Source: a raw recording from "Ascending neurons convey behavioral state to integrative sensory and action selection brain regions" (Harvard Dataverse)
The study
A screen of ascending neurons, which run from the fly's ventral nerve cord to the brain. Their axons are imaged by two-photon microscopy while the tethered fly behaves on a ball, spontaneously or after CO2 puffs.

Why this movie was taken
One recording of many; each of 50 lines, labelling different neurons, has one representative video. Adult female Drosophila, SS51038 split-Gal4 > OpGCaMP6f, tdTomato. Top: side camera, fly facing right, scale unknown. Bottom: simultaneous cross-section of axons in the neck connective; cyan is OpGCaMP6f (calcium), red is tdTomato (activity-independent), whitish is both. White outlines and magenta numbers are the authors' axon ROI marks and can hide part of an axon. About 0.18 µm/pixel horizontally; vertical scale unknown. 300 frames at 30 frames/s, 0 to 9.97 s; the two-photon image updates only about 4.3 times/s, and the fastest leg steps are barely resolved. No CO2 puff is recorded here. The window was picked automatically from fluorescence traces. The video is compressed, cropped and shrunk; the two-photon panel is not dF/F, speckle can mask small changes, and black or warped margins are probably padding or motion correction.

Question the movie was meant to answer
What does the fly do, and does calcium signal in the marked axons vary with its behaviour?

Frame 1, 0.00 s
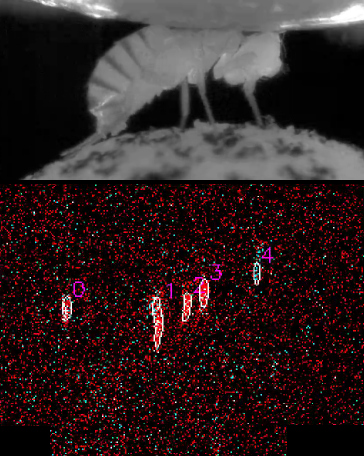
Ascending neurons carry information from the leg and body circuits of the ventral nerve cord up through the neck to the brain, probably telling it what the body is doing. Here their axons are cut in cross-section in the neck connective. Each spike train admits calcium, which OpGCaMP6f reports as brighter fluorescence. The indicator smooths activity over hundreds of milliseconds, so it can follow bouts of behaviour better than single steps. tdTomato does not respond to calcium and marks where the axons lie, so a GCaMP rise without a matching tdTomato rise would point to activity rather than movement of the tissue. The test is whether these axons become active with walking, grooming, posture changes or rest.

At the start the fly appears to be standing, with its visible legs extended onto the ball and its abdomen curved down so that the tip reaches the surface; one frame cannot show whether it is moving. Axons 0 to 3 are dominated by tdTomato with only scattered GCaMP signal, some of it near the top of axon 1, suggesting low calcium. Axon 4 shows little tdTomato and a few GCaMP pixels, so its state is harder to judge. This is a provisional baseline, since dim GCaMP does not prove silence.

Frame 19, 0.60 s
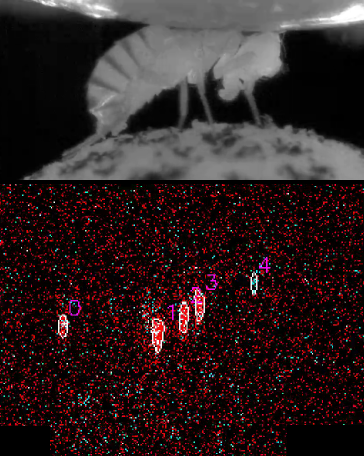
The fly stays planted and extends its proboscis. The mouthparts are tucked under the head until about 0.37 s, bulge out over the next tenth of a second, and are still lengthening at 0.60 s, while the visible legs and abdomen hold their posture. Muscles in the head move the proboscis, and their motor neurons have dendrites in the brain's subesophageal zone [PMC7316511], so this act need not involve the leg circuits of the nerve cord.

The marked axons shift together in the neck as the proboscis comes out, and tdTomato moves with them, so the connective itself is displaced, perhaps because the movement tugs on the gut and other neck tissue. None of the axons shows a convincing GCaMP rise. The sparse GCaMP beside axon 1 resembles the signal near its top earlier and is now outside the outline, so I would not call it activity. This is essentially one neural image early in the extension, and a slower calcium rise could still follow.

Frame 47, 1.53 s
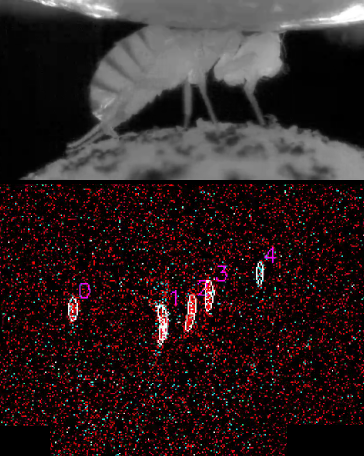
The fly starts moving its hind legs while its proboscis is still out: the first hind tarsus swings up behind the abdomen at about 0.70 s, just before the extension peaks near 0.8 s. The strokes then repeat several times a second as the mouthparts withdraw, between about 0.9 and 1.5 s, and the visible front and middle legs keep their places on the ball. The hind tarsi stay close together as they extend, lift and drop. This looks like posterior grooming, probably hind-leg rubbing, a rhythm that nerve cord circuits could generate without stepping, and it overlaps with the head movement rather than following it.

Axon 1 shows a clear GCaMP rise. It stays dominated by tdTomato in the images beginning at 0.67 and 0.90 s, then its GCaMP roughly doubles in those at 1.13 and 1.37 s, with no matching tdTomato rise. Axons 2 and 3 stay dominated by tdTomato, and axons 0 and 4 show no convincing change. Because all the axons shift together with the mouthparts, yet only axon 1 brightens, spiking is a better explanation than displacement alone. The rise appears within about half a second of the first hind-leg stroke, but also just as proboscis retraction begins, so either could be its correlate.

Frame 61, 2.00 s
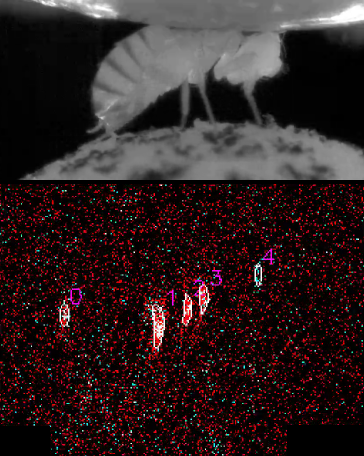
The fly keeps grooming at its rear: the hind tarsi swing out, drop and draw back under the abdomen tip several times a second, while the visible front and middle legs stay planted and the proboscis stays tucked. The planted legs probably hold the body steady while the nerve cord drives this hind-leg rhythm.

Axon 1 still shows GCaMP overlapping its tdTomato in both neural images of this interval, so its calcium has stayed raised across repeated strokes. With no new proboscis extension, this favours a link to the hind-leg bout, although slow decay of the earlier response could contribute. The signal does not visibly follow single strokes, which indicator kinetics and imaging rate would blur anyway. Axons 2 and 3 remain mostly tdTomato. Axons 0 and 4 look brighter in GCaMP in one image but not the next, after all the axons shift together, so I would not call that activity.

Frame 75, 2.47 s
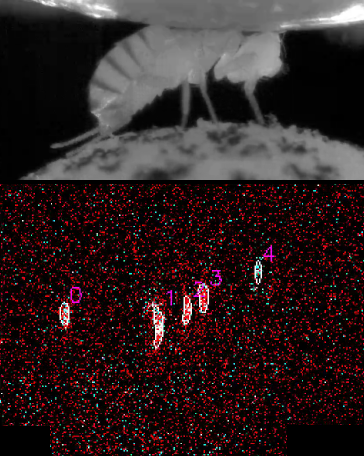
The fly continues its hind-leg rhythm, now with the tarsi reaching further out behind the abdomen than at 2.00 s. They stay extended, drop along the ball at about 2.37 to 2.40 s, then lift clear again by 2.47 s. The visible front and middle legs remain planted, so this still looks like posterior grooming, probably hind-leg rubbing, rather than stepping.

Axon 1 keeps its raised calcium. GCaMP overlaps tdTomato along much of the axon in the first new neural image, and somewhat less densely in the next, which is too small a difference to call a decline. The persistence, with the proboscis still tucked, strengthens the link to the hind-leg bout, although no pause has yet tested it. Axons 2 and 3 stay mostly tdTomato, so the calcium rise is not shared by all the axons. Axons 0 and 4 show a little more GCaMP in the later image, but this again coincides with a tissue shift, so weak activity there remains only a possibility.

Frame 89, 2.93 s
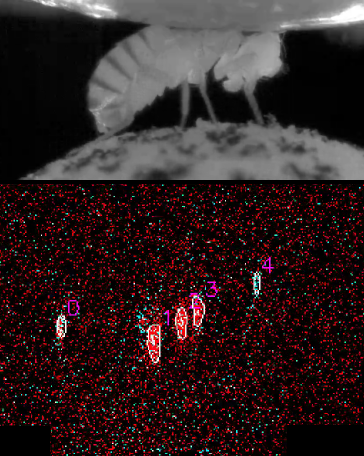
The fly ends its hind-leg bout and then extends its proboscis again. The last stroke finishes at about 2.50 s, when the hind tarsus is set down on the ball behind the abdomen, where it stays. The mouthparts begin to emerge at about 2.8 s and are further out by 2.93 s, while the other visible legs stay planted. At about the same time the abdomen tip starts to lift away from the ball and the planted hind leg.

Axon 1 loses its extra GCaMP in the first image after the strokes stop, beginning at 2.53 s, and is dominated by tdTomato in the next one too. Its calcium is therefore low before the proboscis visibly emerges, which fits activity tied to the hind-leg bout. The fall completes within one image, about a quarter of a second, so tissue movement may sharpen it: all the axons start to shift here, and a GCaMP-rich patch with little tdTomato now lies just outside axon 1's outline, perhaps a neighbouring neurite. Yet axon 1 lies close to where it was at about 2.1 s, when its GCaMP was roughly twice as high, so displacement within the image does not explain the whole change. The shift also begins before the visible extension, so proboscis movement alone may not cause it. Axons 0 and 4 show no convincing calcium change.

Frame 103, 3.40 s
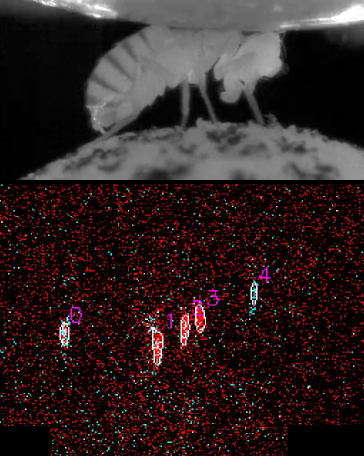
The fly continues to extend its proboscis to a peak at about 3.40 s and at the same time raises its abdomen. The tip pulls clear of the hind leg, exposing that leg braced against the ball, and a short pale terminal structure becomes visible, probably the ovipositor or anal plates. The visible front and middle legs stay planted and I see no return of the hind-leg strokes, so head and abdominal muscles are moving without stepping. Abdominal motor circuits lie in the nerve cord, so this lift is the kind of posture change that ascending neurons could report.

Axon 1 stays dominated by tdTomato in both new neural images, so its calcium remains low for about half a second of proboscis extension. This weakens extension as the cause of the earlier rise and fits the hind-leg bout better, though a response to retraction is still possible. The axons shift together again at about 3.23 s, and the GCaMP-rich patch stays just above axon 1's outline.

Axon 0 carries about a third to a half more GCaMP than its average before the bout ended, without more tdTomato, and axon 4 is slightly raised too. Both changes are still within reach of noise and movement, but they begin as the abdomen lifts.

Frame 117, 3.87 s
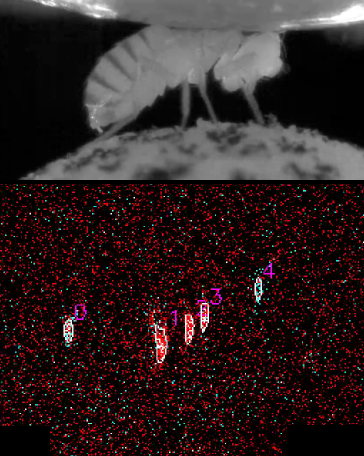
The fly retracts its proboscis gradually: the mouthparts are roughly a third of the way back by 3.63 s and nearly tucked beneath the head at 3.87 s. The abdomen meanwhile keeps rising, so that more of the braced hind leg shows beneath it. The visible front and middle legs stay planted, so the fly is changing posture without stepping or renewed grooming.

Axon 1 stays dominated by tdTomato in both new neural images, so calcium has not risen by early in the retraction. This again favours the hind-leg bout as the correlate of the earlier rise, though a slower response to retraction could still appear. The GCaMP-rich patch meets the top of axon 1's outline in the first image, then largely disappears as the axons shift together. It may have moved out of the imaging plane or lost calcium, and either way it can contaminate axon 1's reading.

Axon 0 keeps mixed GCaMP and tdTomato signal across both images, well above its level at the start, which makes activity more plausible; axon 4 is only slightly raised. Because the abdomen and proboscis move together here, the signal cannot yet be assigned to either. Axons 2 and 3 remain mostly tdTomato.

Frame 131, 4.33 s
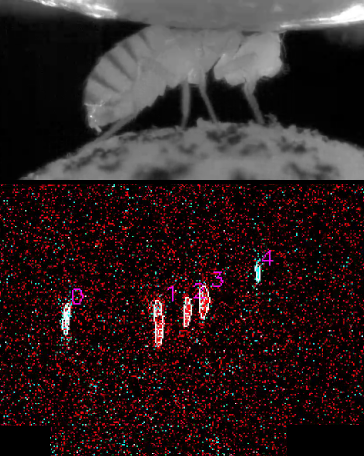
The fly finishes tucking its proboscis by about 4.1 s and stands with its abdomen held up, still creeping higher, while neither the visible front and middle legs nor the braced hind leg makes a stroke. The neck tissue moves too, as all the axons shift together twice, probably as it relaxes after the proboscis retraction.

Axons 0 and 4 are now clearly more active. Axon 0's GCaMP is about twice its level in the first two seconds, axon 4's rises strongly in the second new image, and axons 2 and 3 do not follow. The connective has returned to about where it lay during the hind-leg bout, when both axons were dim, so a sideways or vertical shift within the image cannot explain the gain; a change of depth is less easily excluded. The two axons flank the others, so they could be a left-right pair. Their rise grew while the abdomen lifted, which makes abdominal or hind-leg posture a candidate, alongside proboscis retraction and a slow change of state.

Axon 1's main body stays dominated by tdTomato, although it too has returned to the place it held during the bout. This weakens displacement as the reason for its earlier rise, and no strong delayed response to retraction has appeared. The GCaMP-bearing patch returns beside its top, then falls inside the outline, which makes movement a likelier reason for its disappearance at 3.87 s.

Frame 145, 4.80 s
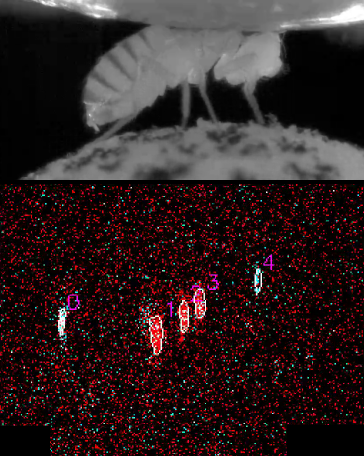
The fly holds its planted stance with the proboscis tucked, and I see no leg strokes, so the nerve cord is not driving visible grooming or stepping. The abdomen is still edging upward behind the braced hind leg, so the stance is quiet rather than motionless. Axon 0 keeps strong mixed GCaMP and tdTomato signal in both new neural images, at about twice its starting level. Axon 4 keeps raised GCaMP too, though less densely than at 4.33 s. Signal that persists about a second after the proboscis began retracting is a poor match for a brief response to that movement. It fits sustained activity, perhaps linked to the raised abdomen and braced leg, or a slow internal state. The outlines cover much of these thin axons, so their exact calcium level stays uncertain.

Axon 1's main body remains dominated by tdTomato during this rest, as expected if its earlier calcium rise belonged to the hind-leg bout. In the second image the axons shift slightly while the legs and mouthparts are still, and the GCaMP-bearing patch reappears beside axon 1's top, outside the outline. The connective can therefore move without leg or proboscis movement, perhaps through gut, abdominal or other internal movements. Axons 2 and 3 stay mostly tdTomato.

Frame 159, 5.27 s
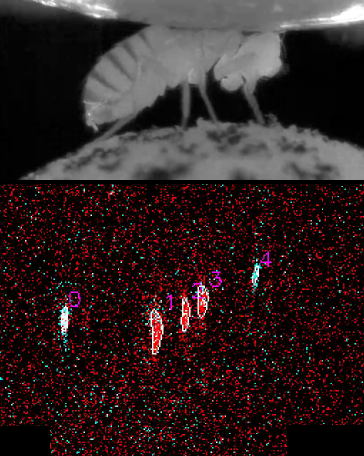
The fly keeps its legs planted and, with the abdomen now almost settled in its raised position, begins another proboscis extension. The mouthparts are still tucked at 5.04 s, then bulge down beneath the head from about 5.17 s, probably driven by head muscles without leg-circuit involvement.

Axons 0 and 4 are strongly active in both new neural images: each carries roughly twice or more the GCaMP it had in the first two seconds, and axon 4's is denser than at 4.80 s with little tdTomato to match. Axons 2 and 3 have not changed, so this is not a general brightening. The gain is visible before the mouthparts emerge, so it could accompany rest, the raised posture or an internal event preceding extension, but cannot be feedback from this movement. At similar positions earlier these axons were dim, so displacement across the image does not account for it, though a small change of depth could still contribute.

Axon 1's main body stays dominated by tdTomato. The GCaMP patch again moves onto axon 1's top with the shift, which is better explained by displacement than spiking.

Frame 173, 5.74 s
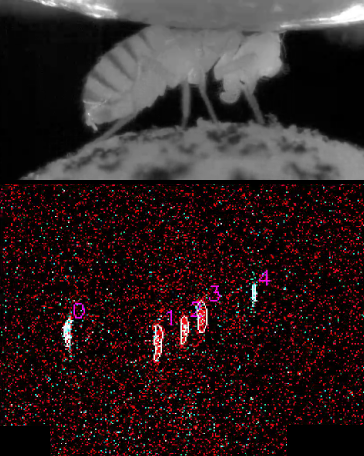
The fly extends its proboscis further and holds it out through 5.74 s, while its visible legs stay planted. Most of the reach is gained by 5.50 s, so head muscles probably now sustain the posture.

Axons 0 and 4 keep clear GCaMP signal in both new neural images, without an obvious step up as extension proceeds. Their calcium therefore looks sustained across rest and extension, rather than newly triggered by the mouthparts. This fits tonic activity or an internal state better than a brief movement response, although their outlines still hide much of the signal.

The connective shifts again in each image, and axons 1 and 2 show a narrower tdTomato profile in the second, so a slightly different level may now be imaged. Axon 1's main body stays dominated by tdTomato, again arguing against extension as its driver, while the GCaMP patch beside its top largely disappears. A few GCaMP pixels appear at axon 3's upper edge in that same image, which displacement explains at least as well as spiking.

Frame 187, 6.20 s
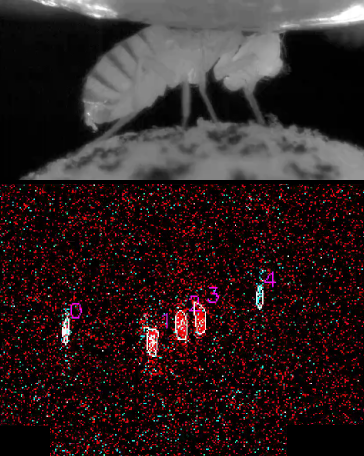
The fly draws its proboscis back. The mouthparts are partly withdrawn by 5.97 s and lie tucked beneath the head by 6.20 s, while the visible legs stay planted, so head muscles again appear to act without stepping or grooming.

Axons 0 and 4 keep GCaMP signal in both new neural images, with no clear step as the mouthparts retract. Their signal has now been visible through rest, extension and retraction, which weakens a link to any one phase of proboscis movement and favours tonic activity or a slower internal state. Axon 0's profile looks thinner in the second image, but the connective has shifted again, so I would not read that as a calcium fall.

Axons 1 to 3 remain dominated by tdTomato. Axon 2's profile broadens again, supporting a reversible change in the imaged level. Axon 1's outline takes in the patch at its top, then excludes it after the shift. The few mixed pixels left inside axon 1 are too little to call a delayed response to retraction.

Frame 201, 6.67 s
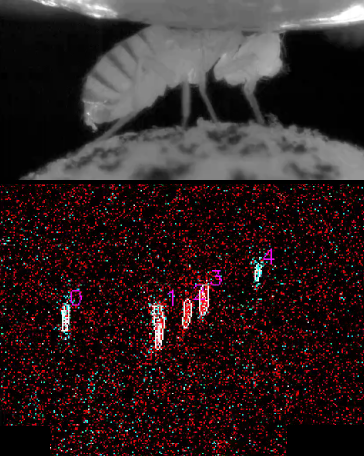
The fly finishes tucking its proboscis by about 6.4 s and returns to a still stance, with the visible legs planted, the abdomen held up and no grooming stroke. The connective moves back in both new neural images, probably as the neck relaxes after the retraction. Axons 2 and 3 appear narrower, which suggests a slightly different level is being imaged.

Axon 1 brightens again. GCaMP mixes with tdTomato along its main body in both images, not only where the outline lengthens to take in the patch at its top, and the level approaches that of the hind-leg bout while its tdTomato is unchanged. Axon 1 lay in about the same place at 4.0 to 4.3 s and was then dominated by tdTomato, so displacement across the image is a poor explanation, though a change of depth cannot be excluded. This probable calcium rise comes without any hind-leg stroke, which weakens the link I drew to grooming. Both rises appeared during a proboscis retraction, but the retraction before this one, ending at about 4.1 s, was followed by none.

Axons 0 and 4 keep clear GCaMP signal into this rest, and axon 4's is denser in the second image. This supports sustained activity in the possible pair better than a response to one proboscis phase.

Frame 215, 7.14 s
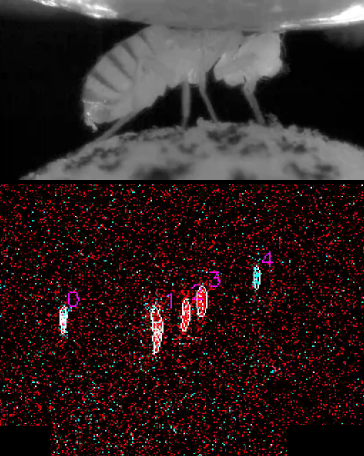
The fly remains at rest, with its proboscis tucked, visible legs planted and abdomen held up, so neither grooming nor feeding-type movements are under way.

Axon 1 nevertheless keeps its second rise. Mixed GCaMP and tdTomato signal fills much of its main body in both new neural images, at a level close to that of 6.67 s. In the first image the GCaMP-bearing patch lies outside the shortened outline, and in the second the outline takes in the top again with little GCaMP there, so the patch is not the source of the signal lower down. Activity lasting over half a second into rest, with no hind-leg stroke, means axon 1 is not tied to grooming alone. It could follow the proboscis retraction, an unseen movement of the far-side legs, or an internal state, and a change in imaged depth remains a rival explanation.

Axons 0 and 4 still hold GCaMP signal in both images. Signal lasting this far into a quiet stance again favours tonic activity, maintained posture or a slow internal state in the possible pair. Axons 2 and 3 stay mostly tdTomato and appear broader in the first image, as the connective keeps shifting without any visible behaviour.

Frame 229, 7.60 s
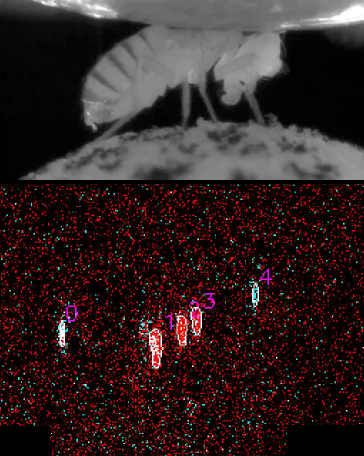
The fly begins another proboscis extension: the mouthparts start to move at about 7.2 s, are bulging beneath the head by 7.37 s and hang well out by 7.60 s, while the visible legs stay planted. This is the fourth extension, with starts roughly 2.0 to 2.4 s apart, so a slow, recurrent drive in the brain's proboscis motor circuits is possible, though four events are too few to establish a rhythm.

Axon 1's second rise is fading. Its main body still holds some mixed GCaMP and tdTomato signal in both new neural images, less than at 6.3 to 7.0 s but more than at 4.3 to 5.3 s, and the GCaMP-bearing patch again lies outside its top after the shift. The extension adds no new rise, as in the previous two, so extension itself is an unlikely driver.

Axons 0 and 4 retain GCaMP signal in both images but show no step up as the mouthparts emerge. The connective shifts at about 7.44 s, so small differences in their density are not secure. Their activity could still reflect a slow state or posture spanning repeated extensions, but they do not visibly respond to each one. Axons 2 and 3 also remain tdTomato-dominated.

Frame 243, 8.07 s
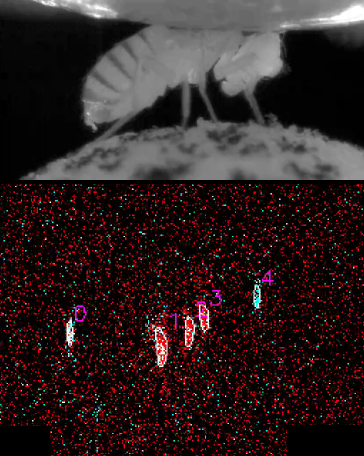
The fly holds its proboscis out until about 7.93 s, then draws it back, and by 8.07 s the mouthparts are partly withdrawn toward the head. The visible legs stay planted, so head muscles are again moving without stepping or hind-leg grooming.

Axons 0 and 4 keep GCaMP signal in both new neural images. Axon 0's profile is broader in the first, then slimmer in the second, but the connective shifts between them and the density inside the outline hardly changes, so I would not read this as a rise and fall in calcium.

Axon 1 narrows during the held extension while the GCaMP-bearing patch beside it nearly vanishes, and its main body is mostly tdTomato. The patch and the wider profile return in the next image, at the end of the held extension, so the imaged level probably shifted and came back. A modest amount of mixed signal lies along the main body in that image, less than in either earlier rise, and the change of level makes it insecure. Axons 2 and 3 stay mostly tdTomato, so this extension gives no clear calcium response so far.

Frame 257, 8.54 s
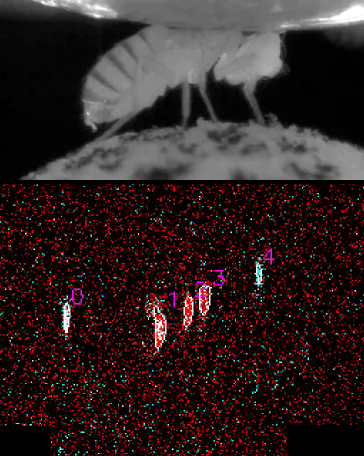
The fly finishes tucking its proboscis by about 8.3 s and returns to a still stance, with the visible legs planted and no grooming strokes. The connective is most distorted around the end of this retraction. In the image held until 8.37 s axon 1 tilts and axon 2 bends into a crescent, while axon 3 broadens, and all three regain their usual profiles in the next neural image. Such rapid, reversible distortion probably reflects neck movement, partly exaggerated by motion correction, so calcium cannot be judged well at that moment.

Axons 0 and 4 keep GCaMP signal in both new images. Axon 0 looks short, then longer and dense with mixed signal, but this follows the shift and is not a secure calcium rise.

Once the tissue recovers, the GCaMP-bearing patch again meets axon 1's top, with some mixed signal lower down. The main body holds more GCaMP than after the retraction that ended near 4.1 s and less than after the one that ended near 6.4 s, at a similar position. A weak post-retraction response is therefore possible, but one image beside a distorted one cannot establish it. Axons 2 and 3 stay mostly tdTomato.

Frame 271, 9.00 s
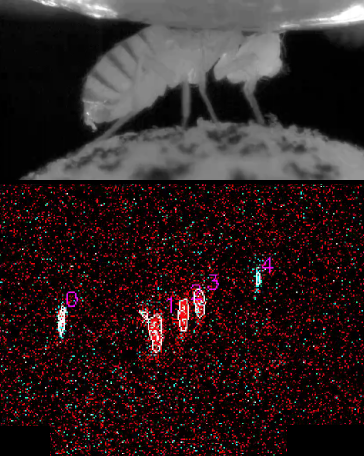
The fly rests between proboscis extensions, with its mouthparts tucked and visible legs planted, so no feeding-type, grooming or stepping movement is visible. If the drive to the proboscis is recurrent, this may be its quiet phase. The earlier spacing of 2.0 to 2.4 s predicts another extension at about 9.2 to 9.6 s.

Axons 0 and 4 still carry GCaMP signal in both new neural images, again fitting tonic activity, the maintained raised posture or a slow state that outlasts single movements. Axon 4 looks slimmer in the second, but all the axons shift at the same time, so this is not a secure calcium fall.

Axon 1's main body is back to being mostly tdTomato. Its outline takes in the upper patch in the first image, then shortens, leaving that patch as an angled spur beside its top. The mixed signal lower down at 8.54 s did not develop into a rise, so this retraction was not followed by a sustained response like the one seen from about 6.3 to 7.0 s. Axons 2 and 3 also remain mostly tdTomato.

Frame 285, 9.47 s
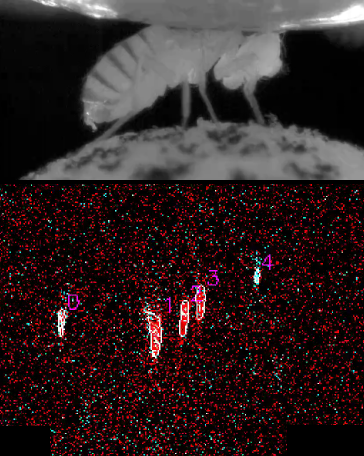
The fly begins a fifth proboscis extension: the mouthparts stay tucked until about 9.3 s, then start to move and bulge beneath the head by 9.44 to 9.47 s, while the visible legs remain planted. This start comes about 2.1 s after the last, within the range the earlier spacing predicted, and strengthens the case for recurrent drive from the brain's proboscis motor circuits, though not for a precise clock.

Axons 0 and 4 keep GCaMP signal. Axon 4's becomes more compact and denser by 9.30 s, but its profile narrows at the same time, so a calcium rise is not secure. Because the latest neural image begins no later than the first movement of the mouthparts, it can hardly show a response to this extension. The connective has barely moved by then, so the large shift seen with other extensions has not yet come.

Axon 1 shows somewhat more mixed signal in the first new image than in the second, too briefly to call a rise. Its outline then lengthens to include the upper patch again, which displacement explains well. Axons 2 and 3 stay mostly tdTomato.

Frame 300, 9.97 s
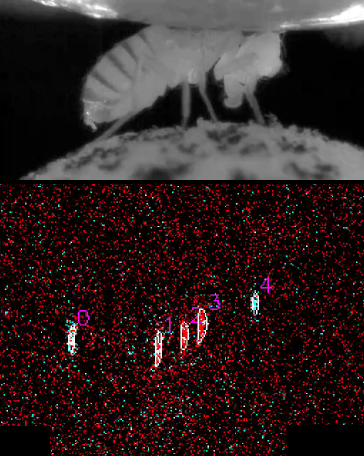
The fly completes its fifth proboscis extension: the mouthparts reach well below the head by 9.74 s and stay out through 9.97 s, while the visible legs remain planted and the abdomen raised. Head muscles probably sustain the proboscis posture, again without stepping or grooming.

The connective moves with it. Axons 2 and 3 first broaden and tilt, then axons 1 and 2 narrow as the GCaMP-bearing patch beside axon 1 disappears. Similar changes came with the held extensions at 5.74 and 7.67 s, so extension probably shifts the imaged level in a repeatable way. Axon 1 is mostly tdTomato in the first image; its mixed signal in the second comes from a narrow profile and is not secure.

Axons 0 and 4 end with about twice the GCaMP they had at the start, sustained across rest, extension and retraction, and they were dim when the connective lay in similar positions earlier. This best fits tonic activity, a slow state, or the abdominal and hind-leg posture held since the lift. Axon 1's strongest rise accompanied the only hind-leg bout, but a second one from about 6.3 to 7.0 s came with the fly at rest after a retraction, so it is not tied to grooming alone. Axons 2 and 3 show no convincing response.

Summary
Ascending neurons carry nerve cord signals through the neck to the brain, and OpGCaMP6f reports their calcium while tdTomato marks axon position. The fly never visibly walked. It kept its visible front and middle legs planted and extended its proboscis five times, starting near 0.4, 2.8, 5.2, 7.2 and 9.3 s. Head muscles, driven by motor neurons of the brain's subesophageal zone [PMC7316511], performed these movements without stepping. One bout of hind-leg strokes, probably grooming, began at about 0.7 s, during the first extension, and ended at about 2.5 s. From about 2.8 s the abdomen lifted off the braced hind leg, settling by about 5 to 6 s and staying up. Axon 1 showed raised GCaMP from about 1.1 to 2.5 s, fell as the strokes stopped, and rose again, with no strokes, from about 6.3 to 7.0 s before fading. Axons 0 and 4 climbed between about 3 and 4.9 s to roughly twice their starting GCaMP and kept it through rest, extension and retraction. Axons 2 and 3 stayed mostly tdTomato. The connective shifted with each extension, as the kymograph through axon 3 shows, so small calcium changes may be movement through the imaging plane.

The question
The movie answers this partly. It clearly shows repeated proboscis extension, one hind-leg bout, an abdomen lift and quiet standing. Axon 1's strongest rise appeared within about half a second of the first hind-leg stroke and ended with the bout, which favours a hind-leg link. But it also began as a proboscis retraction began, and the second rise came at rest after another retraction, so grooming is not its only correlate; two other retractions were followed by little or nothing. At matched positions axon 1 was dim between its rises, so shift within the image is a poor explanation, though a change of depth is not excluded. Axons 0 and 4 vary with something slow: they were dim at similar positions early and bright later, whatever the proboscis was doing, so posture or a slower state fits better than displacement. Axons 2 and 3 show no convincing variation. Walking and CO2 responses are untested here.

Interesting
1. The fly extended its proboscis every 2.0 to 2.4 s without visible food. In tethered flies rhythmic extensions mark a sleep stage, but similar ones occur awake [PMC10881036], so this fly's state is unknown. I am confident of the recurrence, but five events cannot establish a rhythm or function. Longer recordings with arousal tests, or with proboscis motor neurons imaged, could test it.

2. The neck connective shifted with each extension and moved back around retraction, and before the second extension it began to move as the hind-leg strokes stopped. Head or gut muscles may pull on it. I am confident of the coupling but not its cause. Volumetric tdTomato imaging with a labelled gut, or with proboscis muscles silenced, could separate them.

3. Axons 0 and 4 brightened while the abdomen rose and a hind leg stayed braced behind, then both signal and posture persisted. The possible pair may report abdominal or hind-leg posture. Confidence is low to moderate: the rise is probably real, but there was only one such transition, and a slow change of state could produce both. Imposing abdominal or leg positions during volumetric GCaMP/tdTomato imaging would test it.

